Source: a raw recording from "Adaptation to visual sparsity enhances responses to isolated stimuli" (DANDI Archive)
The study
The authors image genetically targeted motion-vision neurons in the optic lobe of living, head-fixed Drosophila viewing light and dark patterns. They ask how ON (brightening) and OFF (darkening) pathway neurons adapt to stimulus sparsity, that is, whether contrast changes are rare and isolated or dense.

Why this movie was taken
It is one of many recordings across cell types, not chosen for what it shows. A female, 2-7 days old (nSyb-PhiC31; R59E08 SPARC-I-GC6f; R42F06), expresses GCaMP6f (brighter = more calcium) in a subset of direction-selective T4/T5 neurons. Top: fluorescence. Bottom: change from each pixel's clip median (grey none, white brighter, black dimmer). One plane; 59.69 s, starting 13.4 min into a 17 min recording; 195 frames, each averaging 4 raw frames, about 0.31 s apart at the stated 13 frames/s (the file also carries a conflicting rate of 3). Stimulus identity and times, and scale, are not recorded. Background was subtracted and images smoothed; large alignment jumps were undone in 4 raw frames, but motion and bleaching were not otherwise corrected. Speckle is photon noise; paired black and white edges or whole-image jumps may be motion, faint stripes stray stimulus light.

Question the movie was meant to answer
Does calcium in the labelled neurons change during this minute of the visual stimulation experiment, where and when, and can this be told from tissue motion?

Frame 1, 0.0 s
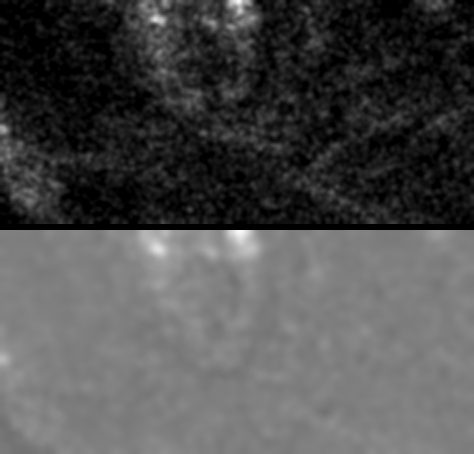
T4 and T5 neurons are the fly's first strongly direction-selective cells. In other work, T4 dendrites in medulla layer 10 collect ON signals and T5 dendrites in lobula layer 1 collect OFF signals; each cell prefers one of four directions and sends its axon to the matching lobula plate layer. Depolarisation opens voltage-gated calcium channels, and GCaMP6f brightens as calcium enters, with a decay of hundreds of milliseconds that blurs fast spiking or graded signals. SPARC labels only a random subset of these cells, so responses can be assigned to small groups of neurites. The experiment asks whether rare contrast changes drive these neurons differently from dense ones.

Labelled processes now form a dim U-shaped band with two bright patches on its arms, a second cluster at the field edge, and thin oblique strands that are probably neurites. I cannot tell which neuropil each belongs to. The patches on the arms and a spot in the edge cluster exceed their own clip medians, while the strands stay near theirs. These local increases lack strong paired dark edges, so raised calcium in a few neurites is plausible, but a tissue shift, focus change or early bleaching could also explain them. Their time course must decide.

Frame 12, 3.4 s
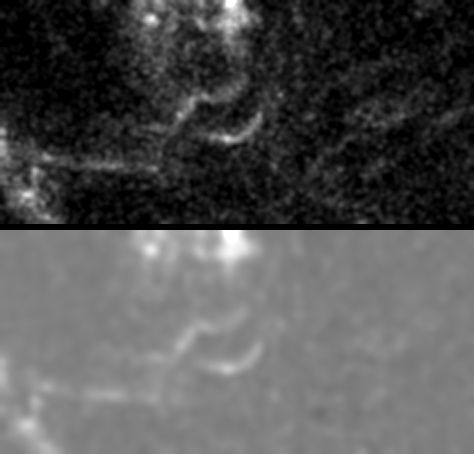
Calcium probably rises in quick succession in several labelled T4/T5 processes. At 3.1 s the band arm nearer the oblique strands and a curved neurite below the band brighten about threefold within one averaged frame, while the far arm is still dim. By 3.4 s the far arm, a second thin curved process, a fine fibre reaching the edge cluster and spots in that cluster have joined, and the first neurite is already weaker. In other work, depolarisation of a T4 or T5 cell raises calcium in its dendrite and axon terminal, so these parts may belong to one or a few cells, though the links between them cannot be traced with confidence.

Both arms and the neurite had also risen modestly at 1.8 s and faded again, and the neurite had brightened alone at 0.6 s. Such repeated rises argue against the early bleaching I raised. Other sites brightened separately, at the field edge beyond the strands at 2.2 s and among the strands at 2.8 s, as expected if different cells have different receptive fields or preferred directions.

The neurite's shape differs between 3.1 and 3.4 s, when a trailing branch disappears, so a changing plane may have brought thin processes into view. With no stimulus times I cannot call these visual responses.

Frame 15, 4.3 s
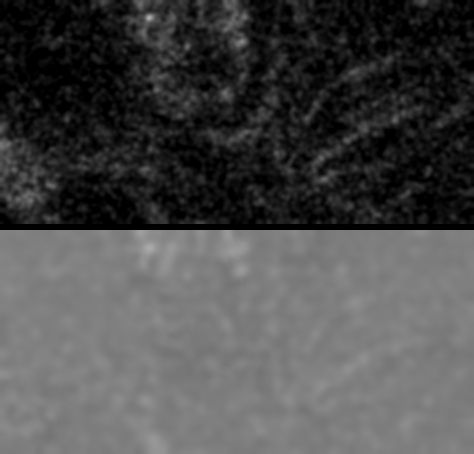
The thin neurites and the arm patches part company here, so they probably do not share one calcium event. The curved processes and the fine fibre to the edge cluster lose their sharp signal within one averaged frame, by 3.7 s, leaving only diffuse glow. The arm patches stay bright through 4.0 s, then fall just as quickly, the near arm losing about 60% and the far arm over 40% of its signal by 4.3 s. A plateau and then a drop fits sustained input to one or a few T4/T5 arbors that then stops, letting pumps clear the calcium.

A fall this steep is near the fast limit of GCaMP6f, but abruptness alone does not prove movement: in another fly of this dataset, T4/T5 processes lose a third to a half of their signal in one averaged frame while the tissue around them holds still. The joint loss of sharpness in several thin neurites still points to some movement through the focal plane, and oblique strands sharpen modestly at 4.0 to 4.3 s. The shared rise at 3.4 s is therefore possible rather than established, and the patches remain the better calcium candidate.

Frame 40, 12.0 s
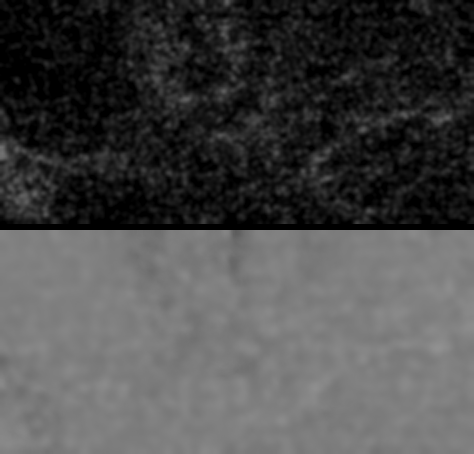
Calcium probably surges repeatedly in separate T4/T5 neurites. The curved neurite below the U-shaped band rises more than fourfold within one averaged frame at 4.6 s, dips at 5.2 s, is high again at 5.5 s and is back near its median by 6.8 s, while the tip of the near arm stays bright. A short oblique segment among the strands appears at 5.5 s and peaks at 7.4 s, when the neurite is only modestly raised. At 8.6 s the near arm and the neurite surge together, and at 9.5 s both arms are bright while the neurite, still resolved, has lost half its signal. The sites combine differently each time, as expected if they belong to cells with different inputs; one movement through focus explains that poorly.

Tissue does move between 10.5 and 11.7 s. The band outline turns dark around a lighter interior as the whole field is displaced, and a process appears at the field edge beyond the strands only while the displacement lasts, so that dimming is not evidence of calcium loss and that process need not be active. By 12.0 s most sites are near or slightly below their medians, which suggests the earlier rises were transient. Their cause, visual or spontaneous, remains unknown.

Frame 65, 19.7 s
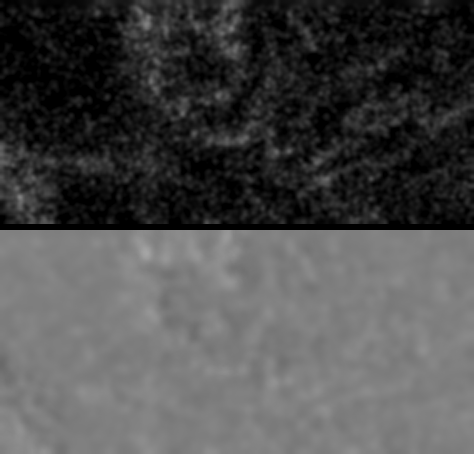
Calcium probably surges first in the curved T4/T5 neurite, then in the band's arms. The neurite peaks at 12.6 s, about four times its 12.0 s level and the strongest of its rises here, and halves by 12.9 s, which fits brief calcium entry followed by clearance and GCaMP6f decay. At 13.5 s both arm ends and a patch between them brighten as the whole field shifts and brings more of the arms into view, so part of that peak is positional.

By 14.5 s the near arm tip is about as bright as at 3.4 s, while the far arm rises less, so the two arms are probably not driven equally. The tip is weaker but still raised at 16.6 s, longer than one GCaMP6f transient should last, so input may have continued or repeated. Because it lies at the field boundary, tissue movement could have exaggerated its peak.

The short oblique segment brightens from 16.3 to 16.9 s, and the neurite has smaller rises at 17.2 and 19.4 s, when the arms are not at their peaks. The neurite's loss by 18.5 s could include defocus. At 19.7 s the band's lighter outer side and darker inner side suggest a small shift, so the faint remaining arm signal is ambiguous.

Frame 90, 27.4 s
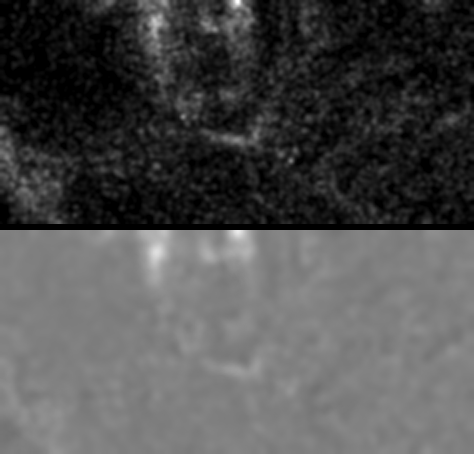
Calcium probably rises repeatedly, and out of step, in the band's arms and the curved T4/T5 neurite. At 20.9 s both arm ends and a patch between them brighten strongly while the neurite is faint. By 21.8 s the arms have fallen below a third of that level and the neurite is bright. The neurite peaks again at 23.1 s, recovers weakly at 24.9 and 26.2 s, and reaches its highest level of this interval at 27.1 s, halving by 27.4 s. The near arm surges at 26.5 s and the far arm is strongest at 27.4 s. Repeated calcium entry explains this better than one decaying event. The short oblique segment has its own brief rises at 21.2, 22.8 and 24.6 s.

The arms rise together at 20.9 s, so my 14.5 s evidence for unequal drive needs qualifying: they probably share some input. The neurite does not follow them and probably belongs to a different cell. The arm surges come at irregular intervals and give no sign of a fixed stimulus rhythm.

Paired edges at 22.2 s accompany a sideways displacement of the whole field, and a process outside the band brightens at 20.3 and 26.2 s for about one frame each time, which refocusing could also produce, so amplitudes remain uncertain.

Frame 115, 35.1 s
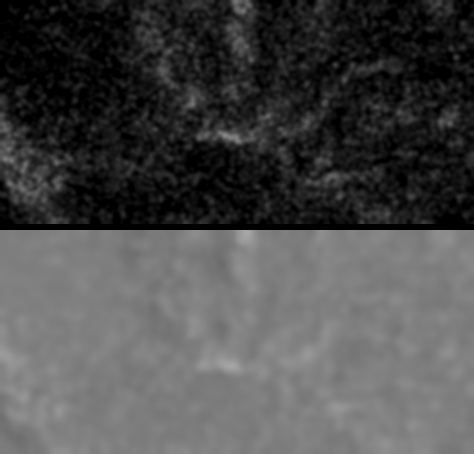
Calcium probably enters the curved T4/T5 neurite below the band in a run of brief surges, at about 28.9, 29.8, 31.1, 33.2 and 33.8 s, the last being the strongest. Between them the neurite falls back close to its median, at 28.6, 29.5, 30.5 and 32.6 s, so most look like separate episodes of calcium entry. The larger peaks lack a strong dark partner, while the band and edge cluster change little, which argues against sideways motion.

The arms behave differently. Both are bright at 28.0 s, fall by about half by 28.6 s, rise modestly at 30.2 and 31.4 s and are quiet at 33.8 s, when the neurite peaks. That supports separate drive to the neurite and the arms.

Focus may still set part of the size. The limb rising beside the band is stronger at 29.8 s, whereas the opposite end extends farther at 33.8 s. A patch at the site of the short oblique segment brightens at 32.6 s, just when the neurite is lost; it may be another cell's activity or a different plane. By 35.1 s the neurite has largely faded, and weak paired edges along the arms suggest a small shift.

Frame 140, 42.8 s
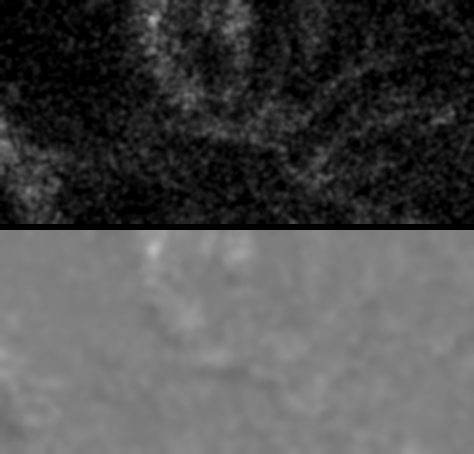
Calcium probably keeps rising briefly in the curved T4/T5 neurite, and at 39.1 s the short oblique segment has its strongest rise so far. The neurite peaks at 36.9, 37.8 and 39.4 s, each time at about two thirds of its 33.8 s level or less, then weakens and is near its median by 41 s. The segment more than triples within one averaged frame at 39.1 s, together with the near arm tip, and fades over about half a second, a pace that fits calcium clearance and GCaMP6f decay. The far arm rises at 37.8 and 42.8 s and the near arm at 39.1 and 42.5 s, so their balance shifts, consistent with unequal drive.

A process outside the band, between it and the oblique strands, flickers up at 35.4, 36.3, 37.5, 38.8, 40.6 and 42.2 s, each time for only a frame or two. Its brightness tends to follow changes in how the strands and field are positioned, so movement through focus probably contributes much of it and it is a weak calcium candidate. At 42.8 s paired light and dark edges at the band's base indicate a small shift.

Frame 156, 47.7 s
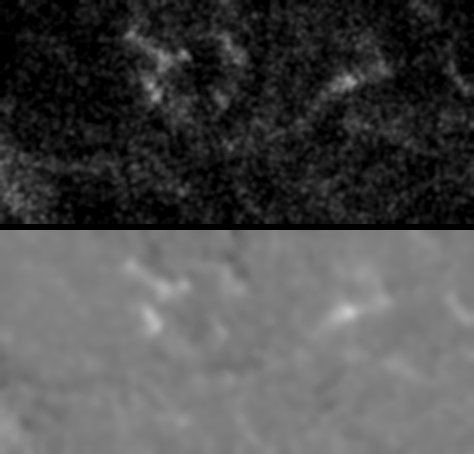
Calcium probably rises in a new set of T4/T5 processes after a quiet spell. The arm rise of 42.8 s is gone by 43.7 s, so it was brief, and the short oblique segment flashes once at 43.4 s. The curved neurite and the former arm ends then stay near their medians. A fine process at the field edge beyond the oblique strands builds from 45.5 s and peaks at 46.2 s, the upper oblique strand follows at 46.5 s and reaches over three times its resting level by 46.8 s, and branched pieces of the far arm and two compact patches on the near arm appear from 46.8 to 47.4 s. Sequential activation like this would be expected if neighbouring cells receive related drive at slightly different times, as when a pattern moves across their receptive fields, though the stimulus is unknown.

When the strand and first patches light up, the dim band, edge cluster and other strands still hold their positions, which supports calcium. A sideways shift begins only at about 47.4 s. By 47.7 s the strand is blurred and kinked and dark edges appear near both arms, so later amplitudes and apparent synchrony are less certain. A slow depth change cannot be excluded for the edge process, which also appeared during the displacement at 11.4 s.

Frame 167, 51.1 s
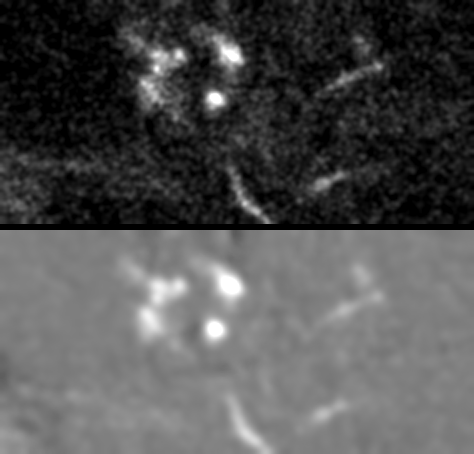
Calcium probably surges in both arms of the band and in a second, steeper T4/T5 neurite below it. Two compact near-arm patches jump about threefold in one averaged frame at 48.0 s, rise again at 48.9 s, nearly vanish by 50.5 s, then peak together at 51.1 s, so they probably belong to one cell or share input. The far arm fluctuates too, dipping at 50.2 s, but runs ahead at the end: it is strong at 50.8 s, when the near patches are still weak. The steep neurite builds from 50.5 to 51.1 s, to about five times its earlier level. It lies lower than the curved neurite, which stays near its median, and a faint line ran along its course before, so it is probably a different labelled process that has become active.

The field has moved sideways by a few per cent of its width since 47.4 s, but the dim ring, strands and fibre persist around the patches, and a similar displacement at 11.4 and 22.2 s showed no patches. Displacement alone therefore explains them poorly. Focus still matters: at 49.2 s both arms dim within one averaged frame as the upper strand sharpens and the short oblique segment appears.

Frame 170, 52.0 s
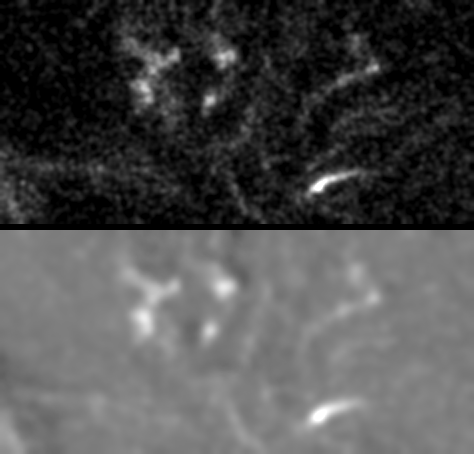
Calcium probably rises sharply in the T4/T5 process forming the short oblique segment, while it falls in the steep neurite and, after a peak at 51.4 s, in the far arm. The 51.4 and 52.0 s frames lie at similar positions, since both resolve the upper strand's bend and faint neighbouring fibres. Between them the segment brightens about threefold to become the brightest structure in view, with no strong dark partner, while the far arm loses about 40% and the steep neurite a third. Refocusing alone explains such opposite changes poorly. The segment may therefore belong to a different cell from the steep neurite, although both were bright at 51.1 s, or be a separately driven branch.

The near-arm patches drop at 51.4 s, recover at 51.7 s and drop again, while the upper strand is nearly lost only at 51.7 s. The tissue sways slightly back and forth between successive frames here, so this exchange probably owes much to movement, and so may part of the 51.1 s near-arm peak. The steep neurite's steadier decline, already marked by 51.4 s, better fits calcium clearance.

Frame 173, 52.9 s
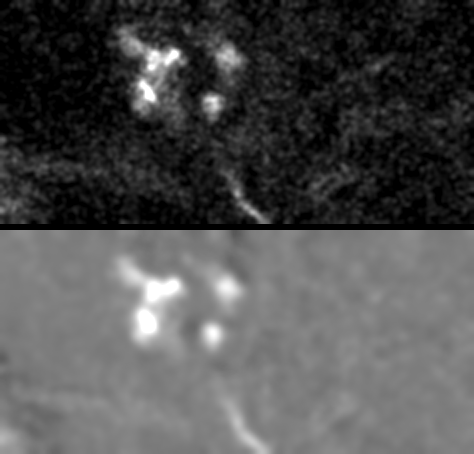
Calcium probably surges in the far arm and rises in the steep T4/T5 neurite below the band. Both are weak at 52.3 and 52.6 s, then brighten by more than twofold within one averaged frame at 52.9 s, with the far arm becoming the brightest structure in view. The 52.3 and 52.9 s frames probably share a similar plane, since both blur the short oblique segment, so refocusing alone explains the rise poorly. Strong dark partners are absent. The near-arm patches rise at the same time but less, so all three sites may share some input, though no link between them is visible.

The segment loses its sharp signal at 52.3 s, returns at 52.6 s resolved but about half as bright as at 52.0 s, and is nearly gone by 52.9 s. The blur at 52.3 s belongs to the tissue's sway, but a fall by half between the two resolved frames, 0.6 s apart, fits calcium clearance and GCaMP6f decay, and supports my reading of the 52.0 s peak as calcium.

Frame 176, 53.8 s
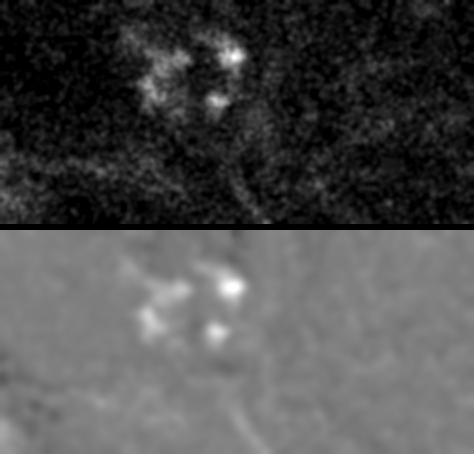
Calcium probably stays raised in both arms of the band while the tissue sways through focus. The far arm and the steep T4/T5 neurite dim at 53.2 s, recover fully and partly at 53.5 s, and dim again by 53.8 s. The short oblique segment does the opposite, sharpening at 53.2 s, as expected if these processes lie at different depths. Movement therefore probably contributes, although speed alone does not prove it: in another fly of this dataset, T4/T5 processes lose up to half their signal between averaged frames and regain it while the surrounding tissue holds still. The far arm's similar brightness at 52.9 and 53.5 s suggests that its calcium remained high or rose again.

The near-arm patches peak at 53.2 s and stay well above their medians through these changes, making them the better candidates for sustained calcium. At 53.8 s nearly every process is blurred and the field has shifted, so the final dimming cannot be read as recovery. The faint upright lines beside the near arm at 53.2 and 53.5 s follow a labelled fibre already present there, so they are probably neurites coming into focus.

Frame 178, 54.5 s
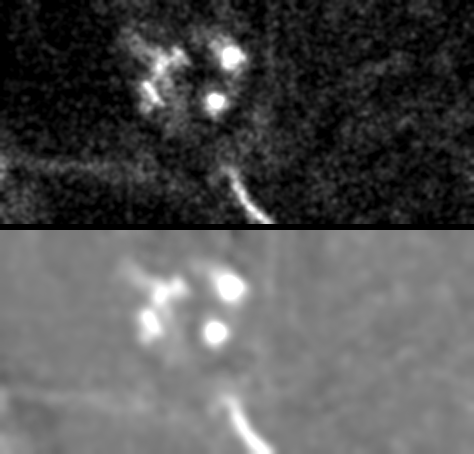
Calcium probably surges in the steep T4/T5 neurite below the band and in both near-arm patches between 54.2 and 54.5 s. At 54.2 s the neurite is already sharply resolved but dim, and fine oblique strands are visible too; by 54.5 s it is about three times brighter and the patches are among the brightest structures in view. Sharpening alone explains this poorly. Strong dark partners are absent, and a rise within one averaged frame suits GCaMP6f. The neurite and patches may share input or belong to one cell, as at 51.1 s, but no link between them is visible.

The far arm behaves differently. It brightens first, at 54.2 s, while the near-arm patches dip, then resolves a bright rod by 54.5 s. The two frames lie at opposite ends of the tissue's sway, and the oblique strands blur again as the rod appears, so depth has probably changed and peak sizes remain uncertain. The recovery after the blur at 53.8 s supports the view that its dimming was not calcium clearance.

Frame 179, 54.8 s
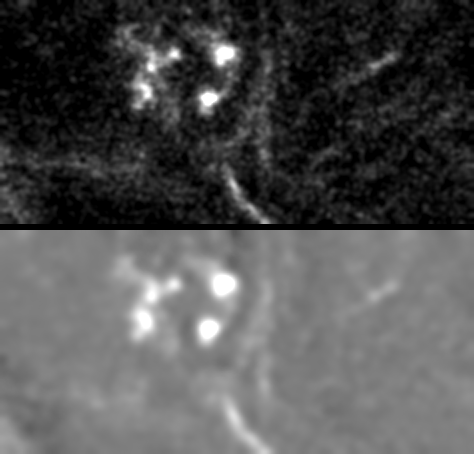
Calcium probably stays high in the near-arm processes while the steep T4/T5 neurite begins to decline. Both near-arm patches remain bright although they, the far arm and the neurite have all shifted a little in the same direction, so the tissue moved sideways and the patches' high signal survived it. Their centres are at the top of the displayed range, which hides part of any fall; their summed signal is in fact 10 to 20% lower. A thin process now curves from one patch toward the other, which strengthens the suggestion that they are swellings of one arbor, perhaps synaptic boutons, and could therefore share calcium entry.

The neurite is still resolved but has lost about 40% of its signal, as expected if calcium clears fast in a thin process, though one averaged frame cannot separate that from defocus. Depth has probably changed too: the far arm's rod gives way to beaded, branching pieces, the upper oblique strand sharpens, and faint fibres appear beside the near arm. Their appearance together is therefore weak evidence for new activity. The far-arm rod may have been a passing view of this branched arbor rather than a separate response.

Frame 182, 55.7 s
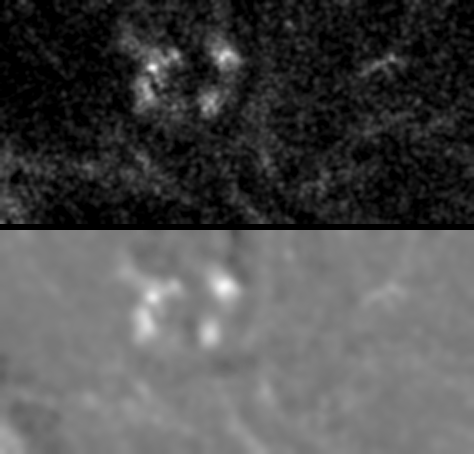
Calcium probably declines in the steep T4/T5 neurite, the near-arm patches and the far arm over much the same period, most strongly in the neurite. All but the far arm change little or rise slightly at 55.1 s. By 55.4 s the neurite has lost almost half its signal, while the patches, still the brightest structures, have lost roughly a quarter and the far arm a similar share. The patches' saturated centres make them look steadier than they are, so a later fall in the patches than in the neurite is not established; thin processes may simply clear calcium proportionally faster. At 55.4 s the neurite is still resolved, but the short oblique segment brightens and the upper strand sharpens as the tissue sways, so part of the neurite's fall could be a change of plane. The curved process between the patches is visible again, which supports a shared arbor.

At 55.7 s the patches dim and spread, the neurite is barely visible, the segment has vanished and the upper strand looks kinked. Loss of focus in so many processes at once points to movement, so this last drop should not be read as clearance. Both arms remain above their medians, so recovery is incomplete.

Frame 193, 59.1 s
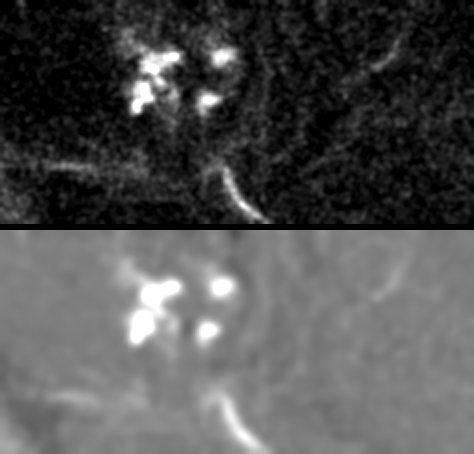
Calcium probably surges in the branched T4/T5 processes of the far arm, which end among the brightest structures of the movie, while the near-arm patches and steep neurite rise again. At 56.0 s the near patches, far arm, steep neurite and short oblique segment all regain their signal within one averaged frame, which supports movement as the main cause of the dimming at 55.7 s. The segment's rise is brief and gone by 56.3 s. The far arm then fades to a faint haze by 56.9 s, just as the near-arm patches and the neurite are bright, so the arms probably receive partly separate input, although a depth change could contribute.

The far arm recovers from 57.5 s, is brighter at 57.8 to 58.2 s, dims with everything else in a blurred frame at 58.8 s and rises steeply by 59.1 s. The upper oblique strand is resolved at 57.2, 58.5 and 59.1 s, suggesting similar planes, yet the far arm goes from weak to intermediate to very bright, which refocusing alone explains poorly. The near-arm patches fluctuate but never return to their medians, suggesting continued or repeated calcium entry. Without stimulus times, sparse, dense or spontaneous drive cannot be distinguished.

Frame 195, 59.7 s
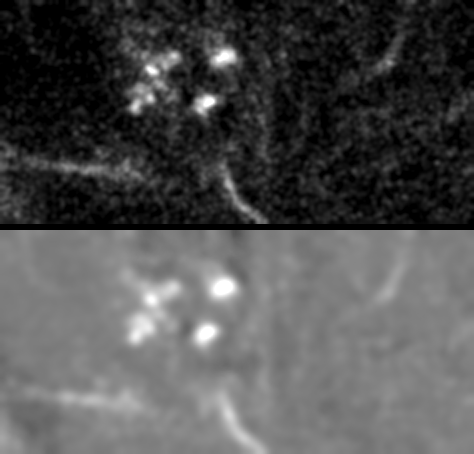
Calcium probably falls in the branched T4/T5 processes of the far arm and in the steep neurite, while the near-arm patches stay high. The far arm dims in two steps, by 59.4 s and again by 59.7 s, to about 60% of its 59.1 s level, a pace that fits calcium removal and GCaMP6f decay after the surge. The upper strand is lost at 59.4 s and resolved again at 59.7 s, yet the far arm does not recover with it, so blur alone explains the fall poorly. The strand's altered bend and the far arm's beaded look mean the plane has not fully returned, so the size of the drop is uncertain.

The lower near-arm patch dips with the blur and recovers, consistent with sustained calcium and with input partly separate from the far arm's. The fine fibre to the edge cluster is longer and brighter at 59.7 s, continuing a slow rise since about 50 s while the surroundings gradually change, so a drift in depth may contribute alongside activity. The movie ends before these sites recover, so it supports localised, asynchronous calcium changes but not their visual cause.

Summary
T4/T5 neurons compute motion direction: in other work, T4 dendrites collect ON and T5 dendrites OFF signals, and depolarisation admits calcium, which GCaMP6f reports. Sparse labelling shows a few neurites, with neuropil and cell type unidentified. Until about 43 s, calcium probably rose briefly and repeatedly at separate sites: band arms (strongest at 3.4, 14.5, 20.9, 26.5 and 28.0 s), a curved neurite (3.1, 4.6, 8.6, 12.6, 23.1, 27.1, 29.8, 33.8 s and smaller rises to 39.4 s) and a short oblique segment (7.4, 22.8, 39.1, 43.4 s). No fixed rhythm is evident.

From about 46 s a different set became active: the upper oblique strand, branched far-arm pieces, two near-arm patches and a steeper neurite, distinct from the curved one. The strand and first patches lit up before the tissue shifted sideways at 47.4 to 48.0 s, and the dim ring, strands and fibre persisted around them. Depth then drifted slowly. The far arm surged at 59.1 s and fell by 59.7 s.

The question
Yes for the fact of local calcium changes, only partly for their size. The best evidence is the onset at 46.5 to 47.1 s in still surroundings, the segment's threefold rise from 51.4 to 52.0 s as its neighbours fell, followed by halving over 0.6 s between similarly resolved frames, and the far arm's rise from 57.2 to 59.1 s. The curved neurite's brightness was not predicted by the field's shifts or by the strands' focus, which favours calcium. The process outside the band largely was, so it is a poor candidate. Motion is real: whole-field displacement at 10.5 to 11.7 s and 22.2 s, a lasting shift of about 3% of the field width after 48 s, and a frame-to-frame sway in the last ten seconds. Rapid flicker alone cannot decide, because neurites in another fly of the dataset halve between frames in still tissue. Without stimulus times, visual drive and sparsity adaptation remain untested.

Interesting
1. The two near-arm patches rise and fall almost as one (correlation 0.94 over the last nine seconds) and a thin process joins them, so they may be boutons of one arbor. I am moderately confident. Their apparent persistence past the steep neurite is inflated by display saturation. Unsaturated volumetric imaging with synaptic labelling would test this.

2. The early arm ends tend to rise together (correlation 0.68) but the curved neurite does not follow them, and the late arms sometimes part (56.9 s). This suggests several cells with partly shared input. Confidence is moderate, because the arm ends lie at the field boundary. Mapping each process's receptive field and preferred direction, then tracing single cells, would test it.

3. The switch near 46 s replaced one active set with another, as a stimulus change or passing pattern could do. Alternatively, fly movement may have displaced the brain while behavioural state altered T4/T5 responses; in other work octopamine signalling shifts their temporal tuning (PMC8371135). Activity began before the sideways shift, so displacement is unlikely to be the whole cause. The link to state is a guess. Recording stimulus and behaviour alongside a red reference, with octopamine signalling blocked, would separate these.

